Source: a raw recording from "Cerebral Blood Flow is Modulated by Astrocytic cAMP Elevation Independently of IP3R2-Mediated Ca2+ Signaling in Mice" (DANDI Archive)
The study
The authors ask whether a rise in cAMP in astrocytes, which wrap the brain's blood vessels, changes vessel diameter, and whether calcium release through IP3R2 is needed. In test mice, cortical astrocytes express bPAC, a bacterial enzyme that makes cAMP under blue light.

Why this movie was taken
It is one of many recordings, from the control group for the bPAC mice, given a 200 ms blue pulse; other recordings use 1 s. The record does not say exactly what the controls express besides the sensor. Male C57BL/6j, about 11 weeks, ketamine-xylazine anaesthesia; somatosensory cortex from above, one-photon macroscope, 560 nm excitation. Astrocytes carry Pink Flamindo, brighter as cAMP rises; vessels are dark and single cells are not resolved. Left: fluorescence. Right: smoothed brightness change from the first 18 s (mid-grey none, white +12%, black -12%). Blood volume, movement and bleaching also change brightness; none is corrected. The clip is an excerpt, 0 to 119.2 s, 150 frames about 0.8 s apart, each averaging four raw frames (5 Hz). Blue light: 18.9 to 19.1 s; an even flash then is light leak. Scale not recorded; the view may be rotated or mirrored.

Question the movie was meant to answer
In a control mouse, does astrocyte sensor brightness or the appearance of the vessels change after a brief blue-light pulse, and if so when and where?

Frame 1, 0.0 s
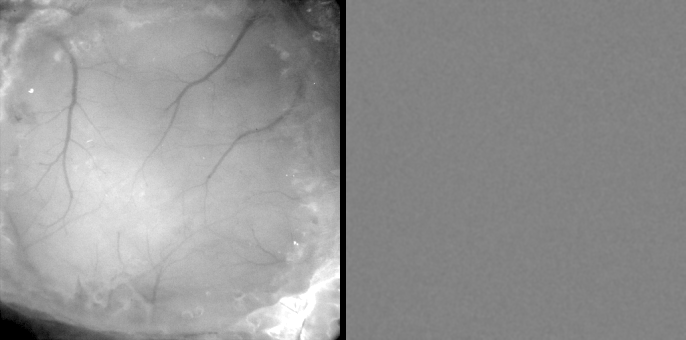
The astrocytes of this anaesthetised mouse's somatosensory cortex appear to be at rest, with cAMP steady as far as Pink Flamindo can report. Their endfeet sheathe the arterioles, capillaries and venules within the cortex. In an astrocyte, adenylyl cyclase makes cAMP, often when noradrenaline or adenosine binds its receptors, and phosphodiesterases break it down within seconds to minutes. Vessel diameter is set by smooth muscle and pericytes, which respond to neurons, endothelium and, probably, astrocytes.

The sensor glow here pools many unresolved cells, mostly in upper cortex. Across it, branching surface vessels stand out because blood lacks sensor and haemoglobin absorbs the 560 nm light; I can't securely separate arteries from veins. The very bright margins are probably autofluorescent tissue at the window edge.

The brightness-change map is uniform, with no patch or vessel outline departing from baseline, though this moment belongs to the baseline itself, so that is a weak test of stability.

At 18.9 s a blue pulse will test what light does in a control, presumably without working bPAC. Without the cyclase, cAMP should not jump; but in other work strong blue light alone has dilated cortical vessels, and added blood would dim the signal.

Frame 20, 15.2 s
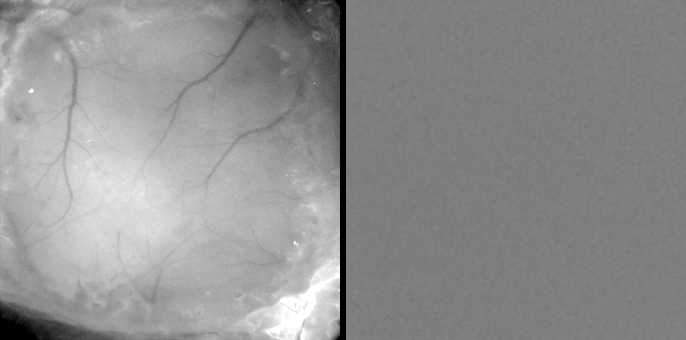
The astrocytes stay at rest through these 15 s before the pulse: Pink Flamindo shows no patch or wave of rising cAMP, so synthesis and breakdown are probably close to balance. The anaesthetic may contribute, since xylazine is known to quiet the locus coeruleus, the source of the noradrenaline that can raise cAMP in cortical astrocytes.

The surface vessels keep their course and apparent width, and no vessel outline emerges in the brightness-change map. Slow arteriole oscillations near 0.1 Hz are common in mouse cortex, and this interval spans about one and a half cycles, but any here are too small to show at this resolution.

At most, the whole field dims evenly by about a percent or less, which fits sensor bleaching better than a local vascular change, though a small global rise in blood volume could look the same. Any response to the blue pulse must stand out against this slight drift.

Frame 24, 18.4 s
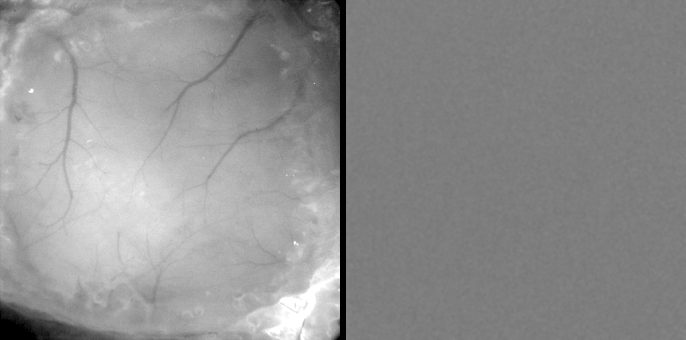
The astrocytes hold their resting state up to the pulse: Pink Flamindo stays level to within the grain of the brightness-change map, with no patch or spreading rise in cAMP. The surface vessels keep the same branches and apparent widths, and none emerges as an outline in the map, so there is no visible dilation or constriction. The slight dimming noted earlier has not grown noticeably.

Because these seconds helped set the reference, small values are expected here. The even map mainly shows that no astrocyte or vessel response was already under way that could be mistaken for an effect of light.

No flash shows either. Each image pools 0.8 s, so if the 18.4 s label marks the start of that window, it could already include the pulse at 18.9 s. Even then, there would have been almost no time for tissue to respond: arterioles typically take about a second to begin dilating, and cAMP usually builds over seconds.

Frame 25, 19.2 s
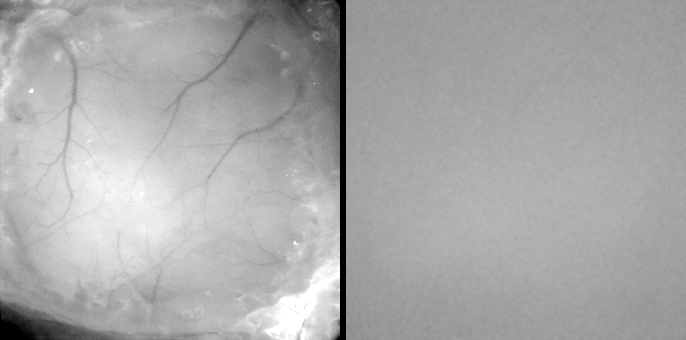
The astrocytes give no readable cAMP response at this moment: the whole field brightens at once, by 3 to 4% on average, because light from the blue pulse reached the camera. The rise covers cortex, vessels and window margins but is uneven, about 5% near the centre of the window and only 2 to 3% at the margins. A real cAMP rise should be confined to sensor-bearing tissue and build over seconds.

The large surface vessels brighten about 0.3% less than the cortex beside them. Much of the added light has therefore probably passed through tissue, where blood absorbs it. It could be scattered blue light, or fluorescence of the sensor or of tissue that blue light briefly excites; one averaged image cannot separate these.

The vessels keep their courses and apparent widths, so smooth muscle shows no detectable response yet, as expected within a second of the pulse. The flash appearing here makes it unlikely that the 18.4 s image included the pulse, as I suggested. If this is only light from the pulse, brightness should fall back at once; a cAMP rise should outlast it.

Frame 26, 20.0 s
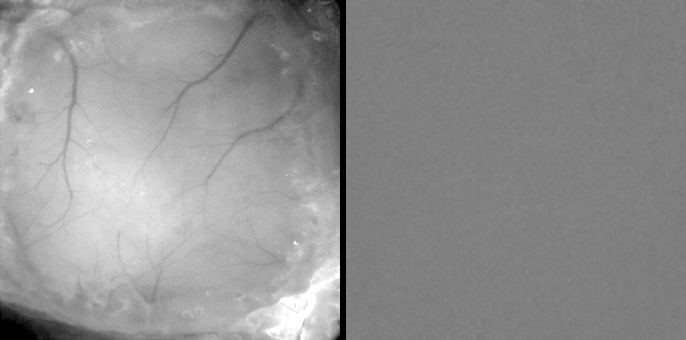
The astrocytes are nearly back at their resting signal within one 0.8 s step of the flash, with no sign that cAMP is building. The margins have returned to their pre-pulse level, but the central cortex, where the flash was strongest, is still about 0.3% brighter than before the pulse. That remainder repeats the pattern of the flash at roughly a sixth of its strength.

Such a brief afterglow could be the tail of the blue light or a short-lived effect of blue light on the sensor itself. Pink Flamindo is built from mApple (PMC5544736), and calcium sensors made from mApple can brighten under blue light with no change in the molecule they report (PMC13167472). A small cAMP rise is not excluded by one image, but one made by a cyclase should keep growing or linger, because phosphodiesterases usually need seconds or longer to clear it.

The surface vessels keep their widths, so smooth muscle has not visibly relaxed or contracted. Only about a second has passed since the pulse; a light-evoked dilation that dims the cortex with extra blood could still develop.

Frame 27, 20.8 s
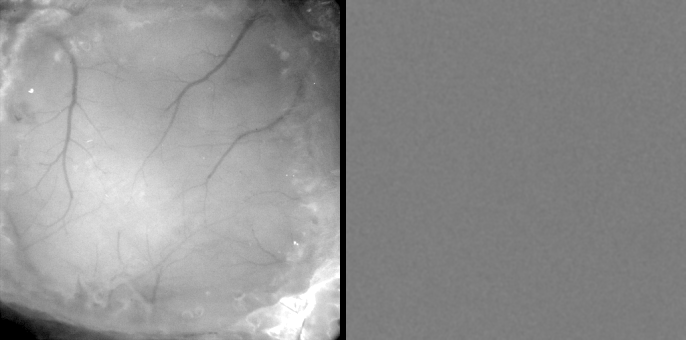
The astrocytes show no cAMP rise, now nearly two seconds after the pulse. Pink Flamindo is within a tenth of a percent of its pre-pulse level, with no bright patch or wave, and the faint central afterglow of 0.8 s ago has gone. So quick a loss argues against cAMP, which phosphodiesterases usually take longer to clear, and favours light from the pulse or a passing effect of blue light on the sensor.

The cortex is a few tenths of a percent dimmer than 0.8 s ago, most clearly at its centre. This is mainly the afterglow fading, because relative to the seconds before the pulse the change is no larger than ordinary flicker. It is therefore not evidence for extra blood absorbing the 560 nm light.

The surface vessels keep their apparent widths and none emerges in the map. Arterioles can begin to dilate at about this delay, so a real blood-volume change should deepen over the next few seconds and probably follow vessels or their territories.

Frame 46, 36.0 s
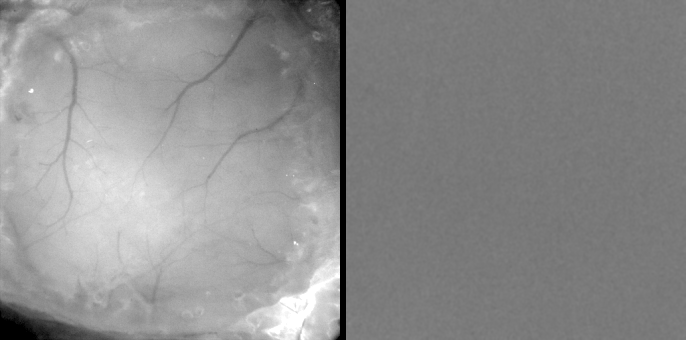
The astrocytes show no delayed cAMP rise in the 17 s after the pulse. Pink Flamindo gains no brightness anywhere, although this is long enough for cAMP made by a light-driven cyclase to build up. That fits a control without working bPAC, but a rise small enough to be cancelled by dimming would be missed.

The cortex dims very slowly, to roughly 0.6% below baseline and slightly more at its centre. The loss runs at about 0.02% per second, the same rate as before the pulse, so the pulse has not visibly changed it. Sensor bleaching is the simplest explanation, though a slow rise in capillary blood volume or a slight fall in resting cAMP could look the same.

The surface vessels keep their apparent widths. Averaged over these seconds, the three largest are paler than the cortex beside them by a little under 0.1%. More blood should make vessels relatively darker, so this argues against the dilation that blue light alone can cause in naive mice (PMC5290324). Bleaching of sensor in the tissue around a vessel could produce it, as could very slight constriction.

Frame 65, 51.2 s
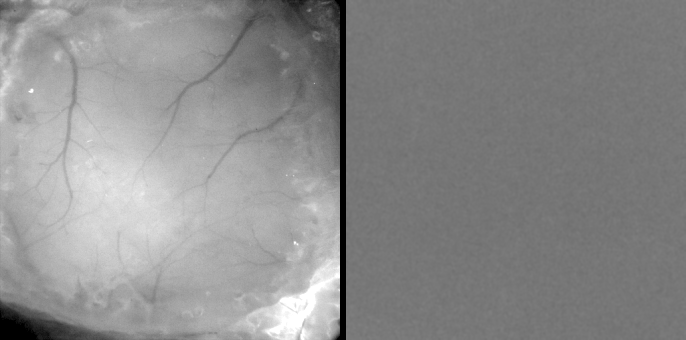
The astrocytes still give no cAMP rise 32 s after the pulse: Pink Flamindo shows no bright patch, wave or late gain. Because even a slow build-up of cAMP should be visible by now if it were large, a sizeable delayed response to this pulse looks unlikely.

The cortex keeps losing brightness gradually and almost evenly, by another few tenths of a percent, to roughly 0.9% below baseline, without the peak and recovery expected of a transient dilation. Continued, steady loss under constant excitation strengthens the case for sensor bleaching, though slowly rising blood volume or falling resting cAMP is not excluded.

The large surface vessels keep their apparent widths and remain very slightly paler than the cortex beside them, by about 0.1% once averaged over these 15 s. The trace is clearest along the long vessel beside one window edge but is present in all three large vessels. So slow a build-up without narrowing fits bleaching of sensor in the tissue better than active constriction, although a constriction below this resolution remains possible.

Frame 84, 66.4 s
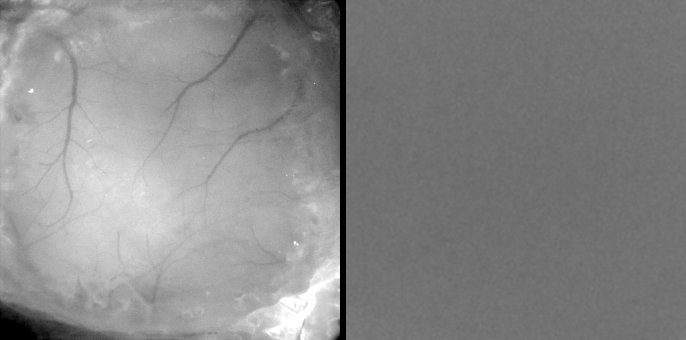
The astrocytes remain without a readable cAMP rise 47 s after the pulse. Pink Flamindo produces no bright patch or wave, and the cortex keeps dimming, to roughly 1.4% below baseline and slightly more through the centre. The loss quickens a little in the last few seconds, from about 64 s. Constant excitation gradually bleaching the sensor explains most of it simply; a slow increase in blood volume or falling resting cAMP could add to it, and brightness alone cannot separate them.

The large surface vessels keep their courses and apparent widths. Their faint paleness persists: averaged over this interval all three are about 0.12% paler than the cortex beside them, strongest near 59 to 60 s and weaker again by the end. Tissue movement is an unlikely cause, because the vessels stay in place to within a few hundredths of an image element. Bleaching of tissue around the vessels accounts for the slow part; the bump near 60 s may be a small passing fluctuation in vessel tone, but is close to the noise.

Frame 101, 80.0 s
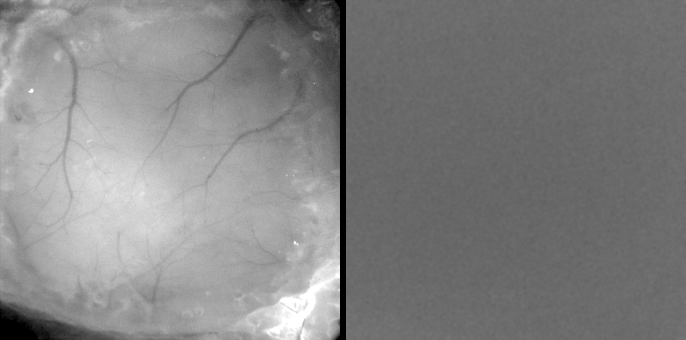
The cortex probably gains a little blood in this interval, while its astrocytes still show no cAMP rise 61 s after the pulse. Pink Flamindo gains no brightness anywhere, and the field dims from roughly 1.4% to 2.1% below baseline, most steeply between about 69 and 74 s and more slowly afterwards. Steady bleaching should not speed up in this way.

The large surface vessels darken along with it: their slight paleness relative to the cortex beside them shrinks from about 0.12% to 0.03%, in all three at once. Extra haemoglobin, from slightly relaxed smooth muscle or a shift in blood pressure under anaesthesia, would darken both vessels and tissue. A weaker lamp should dim vessels and neighbouring cortex by the same fraction, and window margins too, yet the step is about 0.5% at the centre against 0.3 to 0.45% at the margins. A lamp change or lower resting cAMP could still contribute.

The vessels do not widen measurably, so any dilation is very small. With onset about 45 to 50 s after the pulse, it is unlikely to be a direct light response.

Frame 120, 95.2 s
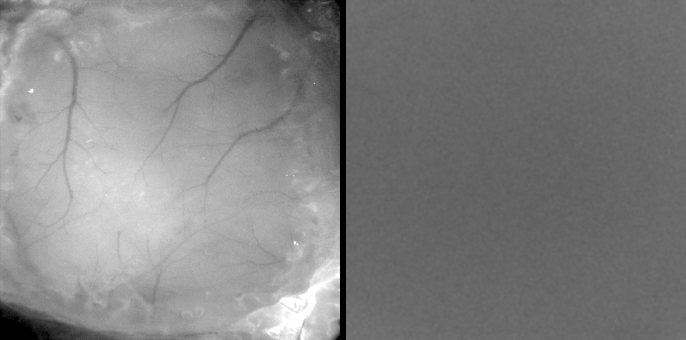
The astrocytes still show no cAMP rise 76 s after the pulse: Pink Flamindo gains no brightness anywhere, and the cortex dims only by another few tenths of a percent, to about 2.3% below baseline, or 2.6% through the centre. The faster loss seen around 69 to 74 s does not continue, and brightness has not recovered from it. A small, sustained rise in blood volume on top of slow sensor bleaching fits; a lasting drop in excitation light or a lower resting cAMP level could also leave such an offset.

The large surface vessels are becoming slightly paler again relative to the cortex beside them, averaging about 0.1% since 83 s after almost losing that difference near 72 to 82 s. The blood they gained may be starting to leave, or tissue bleaching may be catching up.

The dimming grades smoothly from the central cortex to the edges. Uneven illumination, and so uneven bleaching, could produce this as readily as blood in the capillary bed. The vessels keep their apparent widths, so smooth muscle shows no measurable change in diameter.

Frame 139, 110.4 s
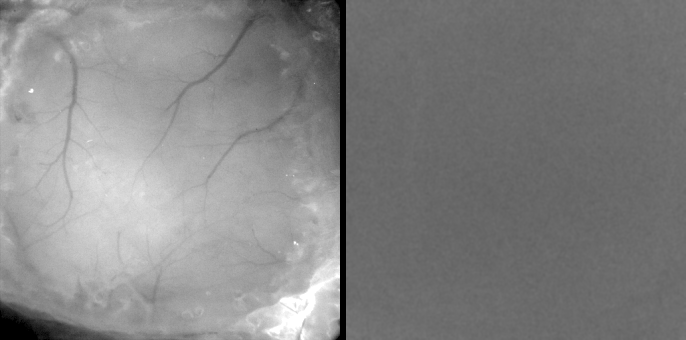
The astrocytes give no localised cAMP response 91 s after the pulse: Pink Flamindo shows no patch or wave. Between about 99 and 102 s, however, the whole field brightens by about 0.3%, then drifts back by 0.1 to 0.2% towards 108 s. It is now about 2.0% below baseline, still above its level at 95 s.

Bleaching can only take signal away, so something else changed. The large surface vessels grow paler at the same time, from about 0.1% to 0.2% relative to the cortex beside them. Less blood would brighten tissue and vessels together in this way, and could be the reversal of the gain inferred around 69 to 74 s. Yet this rise is nearly equal at the window margins and centre, so a small increase in excitation light may explain part or all of the general brightening. A weak rise in resting cAMP would not by itself lighten the vessels.

The vessels keep their apparent widths, so any constriction is too small to resolve here. Coming some 80 s after the pulse, the change is unlikely to be a direct effect of light.

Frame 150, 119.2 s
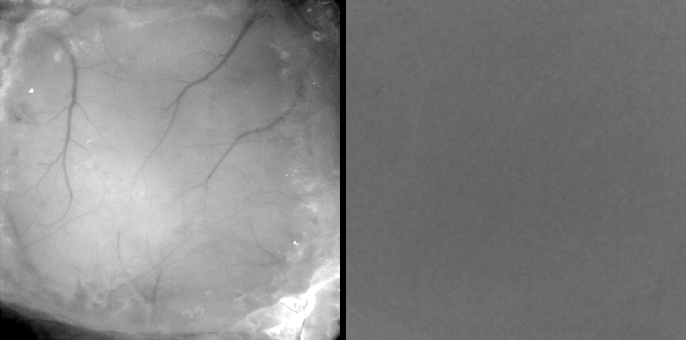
The astrocytes end the clip, 100 s after the pulse, without any cAMP rise that can be told apart from drift. Pink Flamindo shows no patch or wave. The field slips back by only about 0.1% from 110 s, to 2.1% below baseline, so part of the brightening at 99 to 102 s lasts to the end.

The large surface vessels keep their apparent widths to within about 2%, but are now about 0.2% paler than the cortex beside them, the strongest difference of the clip and present in all three. They have stayed in place, so tissue movement is not the cause. The paleness has built from soon after the pulse, interrupted around 70 to 85 s. Bleaching of sensor in the tissue but not in blood fits the slow build-up best, with a passing change in blood volume probably behind the interruption; very slight constriction is not excluded.

In this control, then, the only clear pulse-locked change was the brief flash with its faint afterglow. A small cAMP or blood-volume change hidden in the slow dimming cannot be excluded.

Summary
Astrocytes make cAMP with adenylyl cyclase and clear it with phosphodiesterases; Pink Flamindo reports the balance, pooled over many unresolved cells. Their endfeet wrap cortical vessels, whose diameter is set by smooth muscle and pericytes. Blood also shapes the signal, because haemoglobin absorbs light.

From 0 to 18.4 s the astrocytes stayed near rest, with no patch, wave or vessel outline in the map. At 19.2 s the whole field brightened, by about 5% centrally and 2 to 3% at the margins. At 20.0 s a trace of about 0.3% remained at the centre, gone by 20.8 s. Light from the pulse explains the flash better than cAMP, which should build and clear over seconds.

Afterwards the cortex dimmed at its pre-pulse rate: about 0.6% by 36 s, 0.9% by 51 s and 2.1% by 80 s, with a faster loss around 69 to 74 s, and a partial recovery of about 0.3% at 99 to 102 s. Bleaching explains most of this; blood volume probably shaped the faster loss, and the lamp may also have varied. Large vessels kept their widths but slowly became about 0.2% paler than neighbouring cortex.

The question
Partly answered. The only clear pulse-locked change is the flash at 19.2 s with its brief afterglow, probably light from the pulse, perhaps with a short-lived sensor effect. No sizeable cAMP rise follows at 20.8, 36.0 or 51.2 s, or later, and no vessel measurably widens or narrows. The dimming rate is unchanged by the pulse. Vessels become relatively paler, not darker, in the next seconds, which argues against a light-evoked dilation.

Small or cancelling cAMP and blood-volume changes, and diameter changes below this resolution, remain possible. Other control recordings of this set also show the flash, slow dimming and no large rise. Without a no-pulse or bPAC comparison here, the clip cannot show what bPAC would add.

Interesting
1. Large surface vessels become slowly paler than the cortex beside them, reaching about 0.2% by the end. The trend is secure, its cause less so: bleaching of tissue but not blood is likeliest, since other control recordings show a similar drift, but slight constriction is possible. Two-photon line scans of vessel width would separate these.

2. The cortex dims faster around 69 to 74 s while the vessels darken relative to it; both partly reverse around 100 s. This suggests a small passing rise in blood volume, with moderate confidence, though a lamp change could contribute. Other controls show brightness steps at other times, so the pulse is an unlikely cause. Recording lamp power, arterial pressure and reflectance at a haemoglobin-isosbestic wavelength would test this.

3. A faint afterglow with the pattern of the flash lasts about a second. It could be residual light or blue-light switching of the mApple-based sensor, known for related calcium sensors (PMC13167472); a small cAMP transient is less likely. Comparing a cAMP-insensitive mutant sensor with bare pulse light would tell these apart.

